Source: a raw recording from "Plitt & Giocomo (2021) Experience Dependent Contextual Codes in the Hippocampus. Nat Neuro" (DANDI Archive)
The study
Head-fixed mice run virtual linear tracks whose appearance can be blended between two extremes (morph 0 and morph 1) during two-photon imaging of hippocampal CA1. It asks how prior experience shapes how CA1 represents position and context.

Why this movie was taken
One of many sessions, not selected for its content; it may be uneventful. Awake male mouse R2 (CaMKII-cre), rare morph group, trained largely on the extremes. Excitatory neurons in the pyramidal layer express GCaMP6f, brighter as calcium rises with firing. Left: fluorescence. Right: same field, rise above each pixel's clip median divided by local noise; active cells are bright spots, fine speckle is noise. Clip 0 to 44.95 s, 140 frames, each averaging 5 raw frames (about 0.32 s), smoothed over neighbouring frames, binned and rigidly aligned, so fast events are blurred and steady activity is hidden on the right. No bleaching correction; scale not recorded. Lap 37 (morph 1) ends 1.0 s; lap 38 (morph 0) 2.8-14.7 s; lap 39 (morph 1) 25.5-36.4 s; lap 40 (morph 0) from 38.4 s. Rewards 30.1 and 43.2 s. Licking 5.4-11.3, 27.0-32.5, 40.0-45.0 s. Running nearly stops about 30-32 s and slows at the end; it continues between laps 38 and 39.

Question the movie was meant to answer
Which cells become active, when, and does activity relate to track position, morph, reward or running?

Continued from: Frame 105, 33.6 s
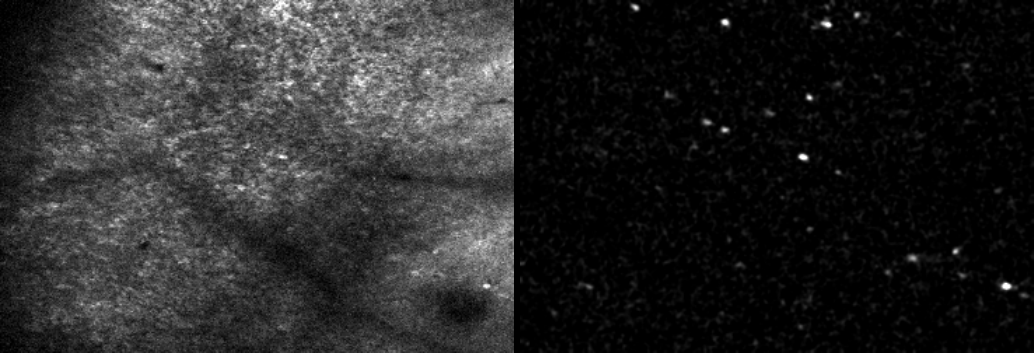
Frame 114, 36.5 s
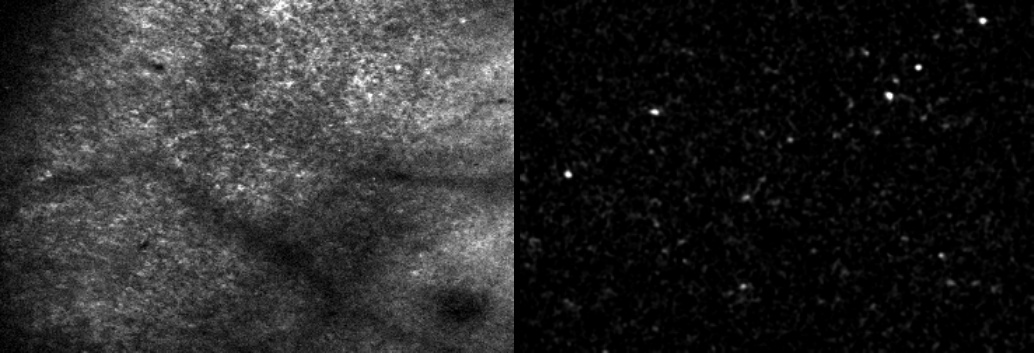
CA1 keeps its relay going through the final part of lap 39 (morph 1) and switches almost completely just before the lap ends at 36.4 s. By 34.3 s the central cell from 33.6 s is silent and the one beside the round dark area is fading, while a touching upper-layer pair lights up. Another upper-layer cell dominates from 34.6 to 35.6 s, probably by sustained firing, then collapses by 36.2 s. The pair separates, its upper member outlasting the lower. Another cell dims, yields to a close neighbour, then brightens again at 35.2-35.6 s, probably with a second burst.

Four of the five strong cells now were already active at 36.2 s, so crossing the boundary did not trigger them. With no licking or reward, end-zone place fields fit.

The touching pair is the same two cells seen late in lap 37, also morph 1, and a cell that flared just after lap 37 ended is rising again at this lap's end. The pattern here resembles the end of lap 37 and not the end of lap 38 (morph 0). Late-track firing therefore repeats across two morph 1 laps but not across morphs, which fits place fields that remap with context.

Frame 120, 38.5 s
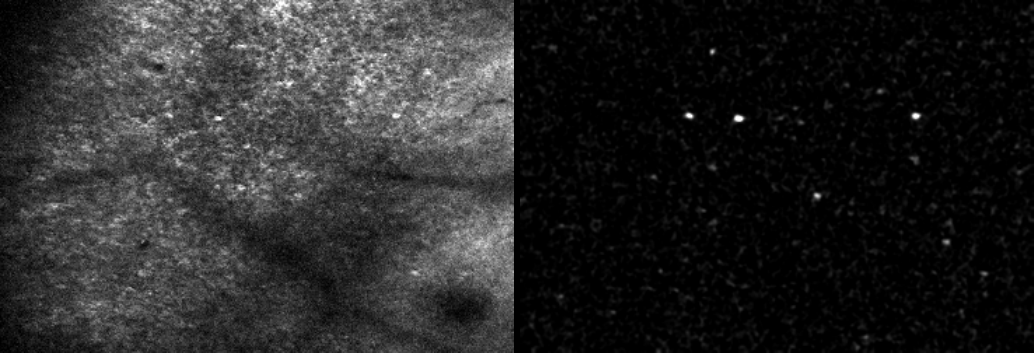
CA1 replays a familiar order of cells as the mouse crosses the short gap after lap 39 and enters lap 40 (morph 0). The lap-end cells fade in staggered order, mostly by 37.2 s. The gap ensemble that follows, about twenty cells at its largest, closely matches the one after lap 37, with a pattern correlation near 0.8 at matched delays. One upper-layer cell near the field's edge, bright from 37.2 to 37.8 s, also fired in that first gap; its signal now extends beyond the soma, perhaps including nearby processes. Above the round dark area, one of two close neighbours leads by 37.5 s and the other outlasts it to 38.2 s. The leader fired about one to two seconds after all three lap ends.

By 38.2 s only one cell is strong. It emerged at 37.8 s, before the lap start, and also fired in both earlier gaps. Two others appear strongly only at 38.5 s. These three are the same cells that were bright at 2.9 s as lap 38 (morph 0) began, while lap 39 (morph 1) opened with different ones. The lower-edge cell of lap 38's start responds only weakly, at about 37.8 s. Early-track firing thus recurs with morph, so lap 39's different ensemble was not simply drift.

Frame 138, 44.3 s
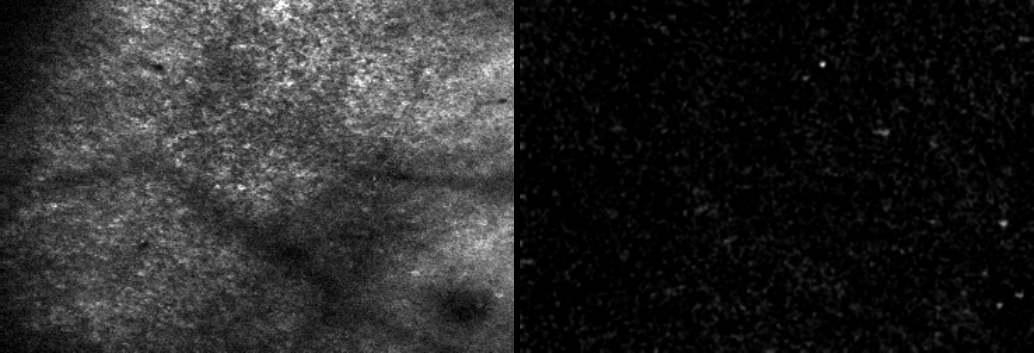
CA1 repeats lap 38's sequence of cells in lap 40, also morph 0, until the reward stop silences it. By 39.5 s about a dozen cells or more are active, mostly in the upper layer, and one strong cell from 38.5 s persists, as it did early in lap 38. Most are replaced by 40.4 s, after licking begins. A touching pair flares at 41.1-41.4 s and is gone by 42.4 s; the same two cells fired at 5.5-6.1 s, near the same 190-200 cm of track. Of 44 cells active over the first 265 cm of lap 38, 28 respond within 40 cm of the same place now, against 2 in lap 39 (morph 1).

One cell just above the vessel shadow fires twice: it is strong at 41.1 s, nearly off at 41.7 s, strong again from 42.0 s, almost alone by 43.7 s and gone by 44.3 s. Both bursts have weaker counterparts at similar positions in lap 38, and the second precedes the 43.2 s reward, so position fits better than delivery. The lower-edge cell from lap 39's reward stays silent.

The relay thins from about 42.4 s and nearly vanishes by 44.0 s, probably as the stop removes running-related drive and halts advance through place fields. The match across morph 0 laps, and not with morph 1, supports place coding that changes with context.

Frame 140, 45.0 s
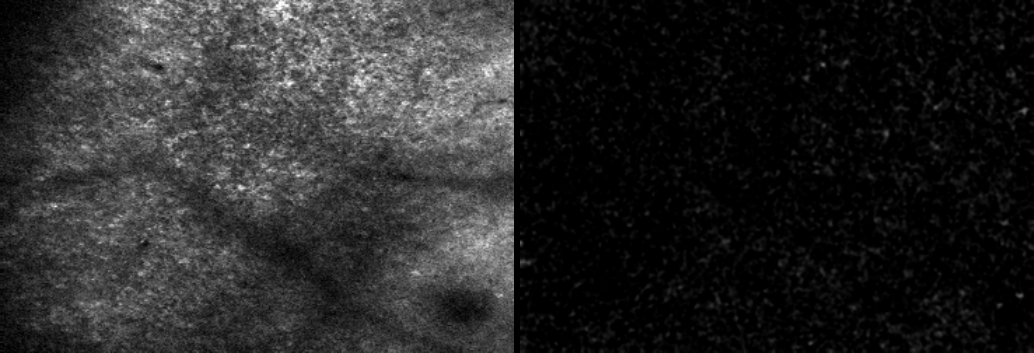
CA1 settles into near-silence as the mouse slows after the 43.2 s reward. The few weak responses left at 44.3 s, one compact upper-layer spot, one toward the field's edge and a pair beside the round dark area, fade together by 44.6 s and are faint remnants at 45.0 s. No strong cell replaces them. This fits calcium clearance after small bursts; the background stays steady and brighter than in the first reward stop, so dimming or a focus shift does not explain the loss.

Licking continues, so for the second time neither licking nor recent reward sustains the ensemble. Both silences coincide with a near-stop, and activity returned after the first once running resumed, so loss of running-related drive, with position no longer advancing, remains the likeliest explanation.

Across the clip, CA1 relays activity through changing groups. Their order repeats at matched positions in the two morph 0 laps and partly at the ends of the two morph 1 laps, but not between morphs, so most of these cells carry position and context together. Cells shared by the gaps are the main exception.

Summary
CA1 pyramidal cells fire in brief bursts; calcium enters and GCaMP6f reports it with a delay. While the mouse runs, small scattered groups take turns, each cell usually bright for about one second, a few for two. About ten cells are active at 0.0 s, late in lap 37 (morph 1), and about twenty in the gap by 1.9 s. Lap 38 (morph 0, 2.8-14.7 s) brings repeated turnover through the lick bout, even as running slows to 15 cm/s. Early in the next gap (16.2 s) cells from the first gap return; then activity thins to a few cells around 22 s although the mouse runs at about 60 cm/s. Lap 39 (morph 1) recruits more than twenty cells by 25.9 s, almost none of them lap 38's cells at the same positions. The relay thins from 29 s and CA1 is nearly silent at the stop (31.0-32.3 s), then restarts as running resumes. The gap after lap 39 repeats the gap after lap 37, and lap 40 (morph 0) repeats lap 38's sequence until the second stop silences CA1 again (44.0-45.0 s). Probably, running permits this activity, while position and context select which cells fire.

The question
Position and morph: yes, for most of the cells that fire early on the track. Of 44 cells active over the first 265 cm of lap 38, 28 responded within 40 cm of the same place in lap 40 (both morph 0), but only 2 in lap 39 (morph 1). Position-matched patterns correlated 0.5-0.8 between laps 38 and 40 and about 0 between either and lap 39. The end of lap 39 resembled the end of lap 37 (both morph 1), not that of lap 38. Place cells that remap with context explain this, as seen in CA1 between distinct environments (PMC4749549). With two laps or parts of laps per morph it is a strong example, not a statistic; a later session from the same mouse showed the same pattern at the track start, two morph 1 laps matching each other while a morph 0 lap differed beyond the first 30 cm.

Running: CA1 nearly falls silent at both near-stops, but not when slowing to 15 cm/s, and fast running in the late gap recruits few cells. So running is not sufficient. Immobility need not mean silence either: in another mouse from this dataset, dozens of cells fired together while it stood still.

Reward and licking: delivery recruits no large ensemble, although two cells flare around 30.1 s, and licking alone sustains none.

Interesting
First, gap cells behave differently from track cells. From about one second after a lap ends, the same cells, including one near the round dark area, fire whichever morph came before (2.3, 16.2 and 37.8 s; pattern correlations 0.35-0.57 across morphs), while in the first half second the pattern depends on the lap just finished. They could code time or distance since the track ended, or the gap's scene. Confidence is high in the recurrence, low in its cause. Varying gap length and running speed would separate these.

Second, a lower-edge cell built up before the 30.1 s reward and persisted into the stop, with a weak return at 32.0 s. It could encode reward approach, or be a morph 1 place cell: it was silent at the 43.2 s reward in morph 0. The later burst might be immobility-related reactivation. Confidence is low. Many rewarded laps, moved or omitted rewards and ripple recordings would test this.

Third, close neighbours sometimes switched in succession (12.0 and 20.4 s), but no more often than if the cells' peak times were shuffled among positions (6.4 against 6.0% of close pairs). Chance adjacency suffices, as expected if CA1 place fields lack topography (PMC12933062).

Fourth, a few somata look bright in raw fluorescence throughout, including one centrally and one near the round dark area, with rises in only a few percent of frames. They could fire steadily or simply hold more indicator. A calcium-insensitive co-label or electrophysiology would separate these.

